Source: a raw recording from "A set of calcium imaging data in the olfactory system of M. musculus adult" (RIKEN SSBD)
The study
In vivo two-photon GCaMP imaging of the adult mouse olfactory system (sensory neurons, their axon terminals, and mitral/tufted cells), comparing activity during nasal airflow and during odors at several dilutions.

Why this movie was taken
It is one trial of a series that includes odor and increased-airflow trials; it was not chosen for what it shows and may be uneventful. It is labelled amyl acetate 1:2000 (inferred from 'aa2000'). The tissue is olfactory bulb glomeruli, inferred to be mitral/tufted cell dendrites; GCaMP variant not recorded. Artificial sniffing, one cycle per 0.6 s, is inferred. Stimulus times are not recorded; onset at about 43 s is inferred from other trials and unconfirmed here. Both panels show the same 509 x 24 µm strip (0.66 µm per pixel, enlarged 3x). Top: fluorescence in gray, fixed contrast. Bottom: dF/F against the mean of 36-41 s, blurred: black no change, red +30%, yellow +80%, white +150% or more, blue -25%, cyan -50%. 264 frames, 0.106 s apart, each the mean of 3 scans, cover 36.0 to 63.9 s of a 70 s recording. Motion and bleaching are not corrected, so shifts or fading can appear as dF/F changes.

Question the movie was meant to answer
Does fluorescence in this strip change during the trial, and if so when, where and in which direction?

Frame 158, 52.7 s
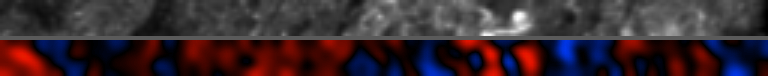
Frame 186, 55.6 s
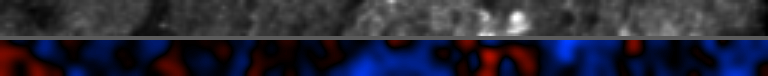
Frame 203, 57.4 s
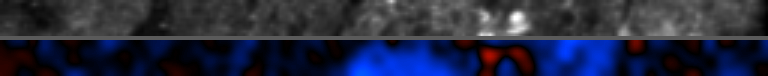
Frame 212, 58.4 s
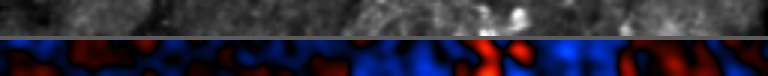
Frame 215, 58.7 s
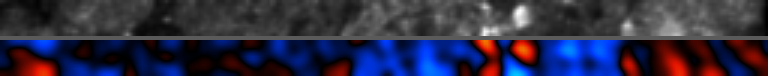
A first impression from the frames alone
Late calcium deficit bounded by glomerular borders begins before the long elevation next door ends. Seen in frames: the territory beyond the body sinks from about 53 s and the central glomerulus from about 53.8 s. At 55.1 s the central glomerulus is broadly below baseline while the adjoining dim territory is still above it, with a sharp border between them. The dim territory drops only at 55.2 to 55.5 s. Both deficits reach about -15 to -20% and last to the end. Inference: the order and opposite signs fit poorly with one common stimulus offset, bleaching or a brightness drift. Slowly growing inhibition, adaptation of ongoing airflow drive, or different offset times per receptor could explain it. The notes report a smaller fall in the same two territories in an increased-airflow trial, so odor is not required.

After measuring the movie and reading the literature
Two smell-map patches dim late in trial
After about 12 seconds of smell or stronger airflow, two patches of one mouse's olfactory bulb became 11-23% dimmer than before the stimulus; the dimming may start a second or so before the probable end of stimulation, but most of it comes around or after that moment.

The tests that would settle this, blank trials, valve times and a z-stack, cannot be run here, and one test I added went against my first reading.

Mitral and tufted dendrites in a glomerulus carry an ongoing calcium signal because the nose responds to air as well as odor. In this strip the bright central glomerulus and the area beyond the soma-like body end the trial below where they began: -18% and -23% with odor, -14% and -11% with increased airflow. That is 2 of 2 territories in 2 of 2 trials, one animal. Edges follow glomerular borders and fine structure is kept. The airflow trial is nearly still after 52 s and its values survive motion regression; in the odor trial regression shrinks them to about -14 and -16%. Odor is therefore not required. A small axial shift is not excluded.

Timing is less certain. Both territories cross baseline while the right half of the dim neighbour is still about 17% up, but they had decayed to about +5% by 48 s, so crossing first does not by itself mean an early event. Fits place their falls at 54.4 and 52.8 s, against 55.2 s for the dim right half. If everything shared one onset, a lead that large would appear in 5.5-6.5% of surrogates for the odor trial and 1.8-3.3% with both trials pooled. This weakly supports the first reader. Against it, 57% to all of each deficit is added after 53.5-55 s by the registered traces, the decline speeds up in 4 of 4 territory-trials after 55.3 s, and beyond breaks at 54.8-55.0 s in the airflow trial. Movement near 51-52 s pulls even the right glomerulus to an early fitted onset in the odor trial. The dim left half also decays early. Opposite signs do not require separate events: the right glomerulus rises after 55 s in the airflow trial.

Could processing have produced it? The three-scan mean and the one-cycle sniff average blur time by about 0.1 and 0.3 s, too little for the lead. The unregistered dF/F display does exaggerate the deficit beyond the body (-27.7% against -23.1%). The excerpt stops at 63.9 s, so recovery is unseen.

Seen: the deficit, its borders, its repeat, the order. Inferred: decline during the stimulus, then an undershoot near its end. Untested: lost input, adaptation or inhibition. The sniff-locked rhythm beyond the body is weaker afterwards, but across the strip that link is weak.

The nearest opened paper, PMC8059884, shows suppression below baseline during odor, tracking glutamate input. A long undershoot around stimulus end was not found in passages read; the likely source paper could not be read.

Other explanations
1. An independent process starting before stimulus end explains the whole deficit. FOR: fitted onsets 54.4, 52.8 and 54.0 s, and the pooled lead test. AGAINST: beyond in the airflow trial, the acceleration after 55 s. About 25%.
2. Motion or focus shift produces the deficit, or only its early onset. FOR: in the odor trial motion regression moves the fitted onset to 52.4 (central) and 51.8 s (beyond), but also gives 52.4 s for the right glomerulus, which has no deficit, so early timing there is entangled with the 51-52 s movement. No z-stack; a small spot near x 160 vanishes in the airflow trial. AGAINST for the deficit itself: the airflow trial is almost still after 52 s apart from one brief 0.9 px jump (later |dy| about 0.3 px or less, correlation 0.98), its levels barely change with regression (-13.4 and -10.1%), and the late maps of the two trials correlate (r = 0.69). About 10% for the deficit; higher for the odor-trial lead.
3. Bleaching or drift. FOR: the body and the dim left half end 6-10% down, so a few per cent could be global. AGAINST: left and right glomeruli average within 5% at 60-64 s, with single seconds to -8%, and the right one is up in the airflow trial. About 5%.
4. Different offset times per receptor: not excluded, not tested.

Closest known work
Nearest: PMC8059884 (opened, passages). Same: mitral/tufted calcium in a glomerulus falls below baseline, usually with its glutamate input. Differs: suppression during odor. What is left: a fall lasting at least 8 s around the probable end of a 12 s odor or airflow stimulus.
PMC13116878 (opened, passages): glomerulus-specific basal activity partly driven by airflow. Differs: awake, slow maps, no offset time course.
PMC5951802 (opened, passages): responses decline during prolonged odor until offset. Differs: pre and post periods were used for bleaching correction; no undershoot in the passages read.
PMC4585128 (opened, passages): 30 s odor weakens later responses. Differs: test responses, not resting level.
PMC3578271 (opened, passages): OFF and inhibited responses. Differs: juxtaglomerular cells; inhibited cells recover rapidly.
PMC6768483 (opened, passages): mild dorsal-bulb suppression by pressure change. Differs: no late undershoot in the passages read.
PMC3027679 (opened, passages): nasal flow shapes bulb activity. Differs: rat units and LFP.
Also opened, with no post-stimulus undershoot in the passages read: PMC4219419, PMC6597857, PMC11908152, PMC5890244.

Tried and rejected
A single strict onset at about 55 s for all falls, my first reading, was weakened by the joint surrogate test. A whole-dim ROI was rejected because its halves differ. Fits without removing the sniff rhythm were unstable for beyond (59.9 s, grid edge); fits after one-cycle averaging resolve onset only to about 1-2 s. Fits to the right glomerulus rise are unstable (52.4 to 59.8 s; 55.8 s after motion regression), so it is not a precise clock. The dim territory of the airflow trial gives no usable break (51.0-59.9 s). "Sniffing stopped" is rejected: the 1.67 Hz rhythm persists. Deficit depth does not simply follow sniff amplitude. Not run because no data: blank trials, valve times, z-stack, glutamate imaging, GABA block. Searches did not find the result.

